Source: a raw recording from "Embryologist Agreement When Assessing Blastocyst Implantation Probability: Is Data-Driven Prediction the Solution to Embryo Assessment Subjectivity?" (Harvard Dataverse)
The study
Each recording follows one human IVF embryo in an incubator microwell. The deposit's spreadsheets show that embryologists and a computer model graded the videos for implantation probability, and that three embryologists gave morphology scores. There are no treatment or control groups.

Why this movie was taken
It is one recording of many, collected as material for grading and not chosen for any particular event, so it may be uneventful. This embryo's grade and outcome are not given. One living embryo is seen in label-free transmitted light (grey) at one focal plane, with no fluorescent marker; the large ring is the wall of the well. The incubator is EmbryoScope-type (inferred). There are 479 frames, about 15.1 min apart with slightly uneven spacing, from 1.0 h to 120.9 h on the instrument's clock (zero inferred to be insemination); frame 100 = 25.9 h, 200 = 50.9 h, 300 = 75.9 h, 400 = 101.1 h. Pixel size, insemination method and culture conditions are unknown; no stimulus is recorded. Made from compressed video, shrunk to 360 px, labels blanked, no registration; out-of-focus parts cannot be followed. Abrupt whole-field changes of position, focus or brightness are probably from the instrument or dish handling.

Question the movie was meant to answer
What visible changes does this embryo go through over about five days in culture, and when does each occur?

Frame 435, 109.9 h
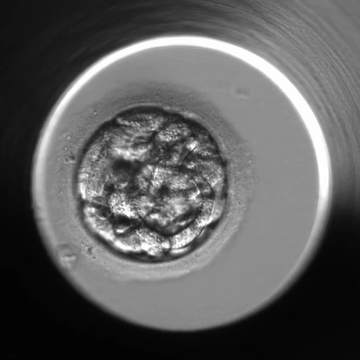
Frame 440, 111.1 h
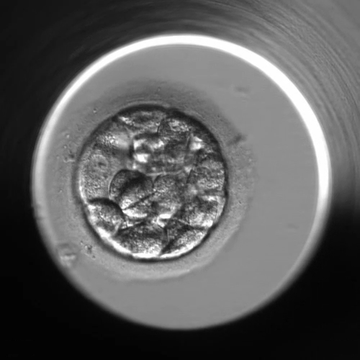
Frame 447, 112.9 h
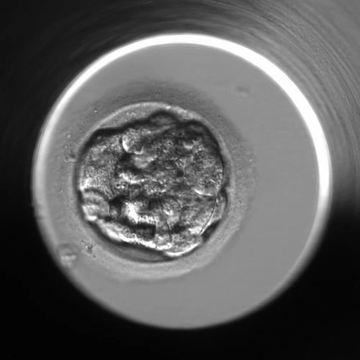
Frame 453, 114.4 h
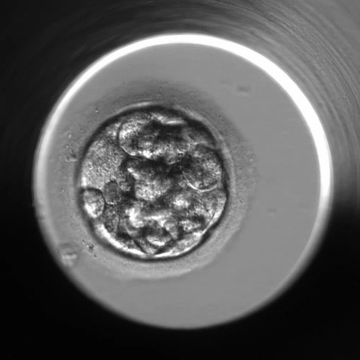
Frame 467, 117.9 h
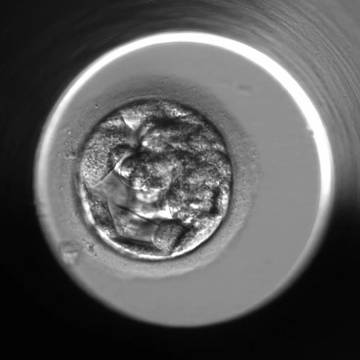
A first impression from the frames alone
A cell rounds up before the first volume loss and is still round just before the second. Frames: a small rounded cell appears by about 112.4 h, one or two frames before the loss at 112.9 h. It stands out sharply at 112.9, 113.9 and 114.4 h, just before the loss at 114.6 h. By 117.4 to 117.9 h this part of the wall is flat and taut, and no loss occurs in between. Inference: a rounded or poorly spread wall cell may keep a weak seal until it flattens. Established knowledge: trophectoderm mitosis can loosen junctions in mouse. The summary considers this only for the third loss. The long rounding may mean a slow mitosis, a newly inserting cell or a dying cell.

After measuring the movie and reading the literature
Round wall cell spans two embryo shrinkages
In one human embryo a small rounded cell in the outer wall was present at two of three slight shrinkages, but chance could explain that overlap and the embryo refilled while the cell was still round, so it is not shown to be the leak.

Two tests come first, because they limit the claim. The leak site, junctions and chromosomes cannot be examined in these label-free, single-plane images. And the overlap on which the finding rests, a raised cell at 2 of 3 losses, is unremarkable: chance alone gives it with probability 0.10-0.33, depending on how the raised period is defined.

What is seen is one cell in one embryo. A large domed wall cell at frames 439-441 becomes cleft at 442, and a small dome touching the zona is separately outlined at 443, 111.9 h. This resembles a division, but that is inference. Its apparent height fell from 29 to 23 px by frame 446, returned to 29 at the first loss, and then declined to about 12 px over four hours, through the second loss. So the cell did not become rounder just before the first loss. It was still raised before the second.

The losses are real but small: 11.5%, 4.0% and about 5-7% of traced area, against a frame-to-frame SD of 0.9%. All are contractions by a published 50% volume rule (PMC6993169).

Against the weak-seal reading, area rose 5.7% while the cell was round, its sector ranked only 8-9 of 12 for inward motion at the first loss, and the third loss came after it flattened. Retraction site need not equal leak site.

Several measurements favour the seal reading. No loss occurred in the five hours after the second as the cell flattened. Filling was slower while it was raised. Its sector ranked 3-4 of 12 at the second loss. Other domed wall cells were in view before the third loss. In OTPI_1203 a wall cell rounded at frames 437-440, directly before a 7.6% loss at 441. Yet in that embryo a rounded cell was visible from about frame 408, area grew 19% between frames 416 and 438, and a wall-cell split at 456-457 brought no loss. LNCG_640 and QCFV_894 showed no rounded wall cell standing out before their losses; in QCFV_894 rounding came with the loss. The total is 1 of 3 other movies.

Slow spreading of a new outer cell in a pulsing embryo is my preferred account (about 55%). A several-hour mitosis is unlikely, since human mural mitosis lasts about 51 min (PMC7618924). A weak seal remains possible (about 15%), and so does an inner cell inserting into the wall.

The dataset record does not report this; the source paper was unavailable. PMC7618924 already shows growth-collapse cycles and outer-layer divisions in human blastocysts. What remains new is one descriptive example, not a mechanism.

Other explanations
1) Raised cell as weak seal, about 15%. For: present at 2 of 3 losses; no loss in the 5 h after the second as it flattened; slower filling while raised; its sector is above average in inward motion at 454 (rank 3-4 of 12); in OTPI_1203 a wall cell visibly rounds at frames 437-440, immediately before the loss at 441, and relaxes by 442-443. Against: chance overlap 0.10-0.33; refilling while raised; height falling before the first loss; rank 8-9 of 12 at that loss; third loss with this cell flat. That third loss is not clean evidence against rounded cells in general, because other rounded or domed wall cells were in view at frames 467-473. 2) Slow mitosis, about 5%: human mural mitosis takes 51 +/- 11 min (PMC7618924), but here the cell is raised for about 3 h or more. A division followed by slow spreading is not excluded. 3) Dying cell, about 5%: it spreads and shows no obvious fragmentation. 4) Inner cell inserting into the wall, about 15%: wide zona contact from first outline, but one plane cannot exclude it. 5) Artefact: below 3% that the cell or drops are from focus, drift or splicing.

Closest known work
Nearest opened: PMC7618924 (passages read), light-sheet imaging of human blastocysts. Same: growth-collapse cycles with nuclear volume fluctuations, outer-layer divisions, mural mitosis 51 min. Differs: nuclear label, and the passages read do not test a rounded cell against a loss. PMC6993169 (passages read): contraction (<50% volume) versus collapse (>50%) in EmbryoScope; all three losses here are contractions; embryo-level only. Abstracts only, not opened: PMC3617173 and PMC3162003 (tight-junction control in mouse blastocysts), PMC12043133 (trophectoderm sodium and blastocyst area in mouse). Mouse work linking trophectoderm mitosis to leakage (recalled as Chan et al. 2019) was searched for and not found: a lead, not a test. Left as new: only a label-free description of one cell's flattening across two small contractions.

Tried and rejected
Three outline attempts were discarded (wrong centre; a check: jumps); only a check is used, checked by overlay, and the shift-corrected sector ranks hold for three smoothness settings. My earlier statement that the cell's sector moved most at 454 is withdrawn after shift correction. My earlier count of a QCFV_894 loss at frame 407 is withdrawn: a difference spike is present, but traced area does not fall (16925, 16954, 16783 at 406-408). The QCFV_894 outline misses part of the top edge, so -3.9% at 404 is approximate. Area as sole driver of cell height was rejected. A positive control for division: OTPI_1203 shows a wall cell splitting at frames 456-457 with area rising, 23896 to 24027. Could processing create it? No averaging or z-projection is recorded; compression, downscaling and 15-min sampling cannot create the continuous cell or area drops but hide onset order within a frame. Single-plane viewing could make a tilted or inner cell look like a wall cell, and focus can alter apparent height by a few pixels.

